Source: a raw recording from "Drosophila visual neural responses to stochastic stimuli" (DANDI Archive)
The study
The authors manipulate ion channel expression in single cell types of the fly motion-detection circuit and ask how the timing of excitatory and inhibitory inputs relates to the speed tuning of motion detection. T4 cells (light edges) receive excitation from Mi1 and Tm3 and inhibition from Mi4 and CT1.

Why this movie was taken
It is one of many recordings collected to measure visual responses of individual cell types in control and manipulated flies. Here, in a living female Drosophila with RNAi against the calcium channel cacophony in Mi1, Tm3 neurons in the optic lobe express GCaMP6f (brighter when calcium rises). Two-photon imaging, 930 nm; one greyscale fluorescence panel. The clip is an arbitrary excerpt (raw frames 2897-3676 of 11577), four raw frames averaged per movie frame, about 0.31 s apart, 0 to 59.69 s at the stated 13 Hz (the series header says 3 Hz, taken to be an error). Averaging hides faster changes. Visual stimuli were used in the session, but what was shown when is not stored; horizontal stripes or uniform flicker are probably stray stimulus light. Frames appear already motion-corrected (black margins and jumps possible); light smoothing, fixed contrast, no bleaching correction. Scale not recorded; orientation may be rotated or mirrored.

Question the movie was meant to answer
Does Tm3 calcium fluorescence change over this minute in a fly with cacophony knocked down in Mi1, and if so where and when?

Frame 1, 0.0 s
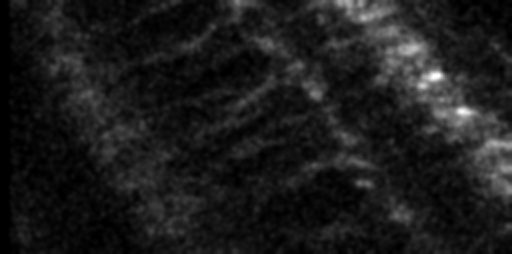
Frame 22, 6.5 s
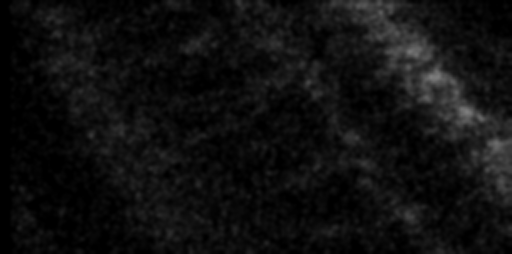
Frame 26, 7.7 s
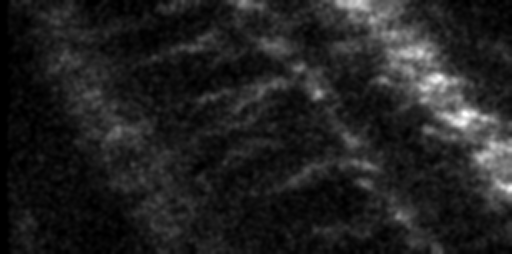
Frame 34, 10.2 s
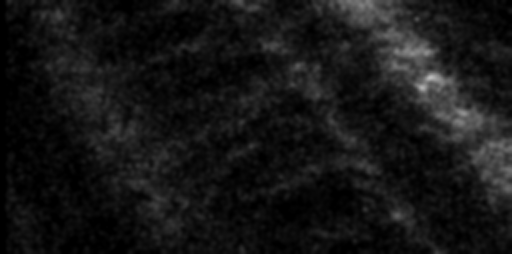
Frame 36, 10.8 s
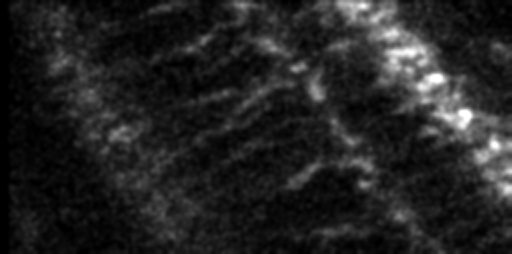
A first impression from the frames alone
Tm3 calcium alternates between about five seconds active and five seconds quiet, in all layers together. The frames show six active spells and five complete quiet spells. Falls come near 1.2, 11.4, 21.5, 31.7, 41.8 and 52 s. Distant layers change by similar fractions (about 40 to 50%), while the tissue between them stays dark. Shared depolarisation by a recurring visual stimulus is the likely cause (inference). Stimulus timing is not stored, and the layout shifts slightly with the cycle, so linked movement remains an alternative. The alternation persists despite cacophony knockdown in Mi1, but one fly cannot show an effect of the knockdown.

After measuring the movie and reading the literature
Fly visual neurons follow a ten-second cycle
In a living fly, one type of visual neuron brightens for about five seconds and dims for five, six times in a minute and in its layers together; two unmanipulated flies show the same rhythm more strongly, so a visual stimulus switching on and off is the likely cause, though its timing was not stored.

No stimulus log, darkness recording or red reference exists here, so the cause of this cycle is inferred. The cycle itself is secure.

Tm3 neurons carry light-increment signals to T4 motion detectors and should respond while a stimulus is on. In this fly, fluorescence has a dominant 10.0 s period, unmatched by 5,000 noise surrogates, with about 5 s active. It falls at 1.5, 11.7, 21.8, 32.0, 41.8 and 52.0 s. Bright band, mid swellings, neurites and left band rise 33, 30, 47 and 37%, in six of six active-quiet pairs, the first truncated. The clip contains seven active spells, two cut by its ends, and six whole quiet spells, one more of each than the first reader counted.

Several measurements went against the simple account. Dark gaps and margins also rise, and a small additive component is present. The brightest puncta barely change and lag, partly because the display clips them. The image shifts about one raw pixel with the cycle, and its sharpness cycles too. Yet the rise remains 1.33-1.43-fold in frames matched for position, and 1.29-fold after adding sharpness as a focus proxy. Axial movement was not measured directly.

Could processing have made it? Averaging four frames hides fast changes and could alias a fast periodic signal; the raw frames were not available to test this. Aliasing would hardly give such structured rises, or the same period in separate flies (inference). Clipping weakens the puncta. The excerpt limits the sample to six cycles. Nothing is projected.

Two of two control flies show the same 10.0 s cycle more strongly. The Tm3-slowpoke fly is only suggestive (p=0.003 at 10 s, 0.11 over all frequencies). Neither of the other two Mi1-cacophony flies shows it clearly; one has irregular bursts instead. Thus it is clear in three of six flies, and one of three knockdown flies. Onset phase also differs among flies.

A protocol of about five seconds on and five off is the best explanation. The record confirms that visual stimuli were used. Depolarisation was not measured, and an effect of knockdown is untested: three variable flies at unmatched depth, with unknown stimuli, cannot show one.

The source paper could not be opened. The nearest opened paper, PMC10673857, already reports visually evoked Tm3 calcium, with another stimulus; PMC7069908 reviews white-noise characterisation of Tm3. What remains is one knockdown fly whose Tm3 cells cycle, which is real and expected.

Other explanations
(a) Stimulus-linked brain movement or focus change makes most of the signal: about 0.06. For: x shift and sharpness cycle at 10 s; the bright-band pattern differs between states (leave-cycle-out AUC 0.94, though mean patterns correlate at 0.94). In control other4, movement alone explains 46% of variance (state 86%). Against: effect survives x/y regression, shift matching and the sharpness proxy. Axial movement was not measured directly.
(b) Stray stimulus light or scattered light: about 0.03 as main cause. For: +12.5-unit additive term, dark regions up 8-15 units. Against: structures rise about 50-110 units, and controls have no positive additive term. Stray light would itself imply a cycling stimulus.
(c) Intrinsic 10 s rhythm: about 0.03. Against: same period and duty in 2 of 2 controls. Not excluded without darkness.
(d) A consequence of Mi1 cacophony knockdown: below 0.01 for the cycle itself, since both controls have it.

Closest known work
Nearest opened: PMC10673857 (passages): Tm3 and Mi1 calcium responses to expanding UV discs, 10 flies each. Same: visually evoked Tm3 calcium rise. Differs: stimulus, no cacophony knockdown, no 5 s alternation in passages read.
PMC7069908 (passages): review of white-noise calcium characterisation of T4 inputs, Tm3 being band-pass. Differs: temporal filters, not slow epochs.
PMC13211874 (passages): full-field flashes give transient then sustained Mi1 calcium. Differs: Mi1, not Tm3.
PMC9474608 (source): could not be opened.
Left as new: only that Tm3 cycles with Mi1 cacophony RNAi in one fly, which may already be in the unread source paper.

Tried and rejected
Same fluctuation replayed in each active spell: correlations 0.16, 0.42, 0.09, -0.13; not established.
Shared phase from raw frame 0: differs among flies.
Slow puncta as a separate calcium compartment: in control other4 0% of the brightest pixels lag over 2 s; in other5 20% lead or lag, along one edge; in the main movie 12% do, where clipping and x shift coincide. Not supported, not excluded.
Tm3-slo other6 as a clear repeat: downgraded after the surrogate test.
Bursts in other3: large, irregular, outside this finding.

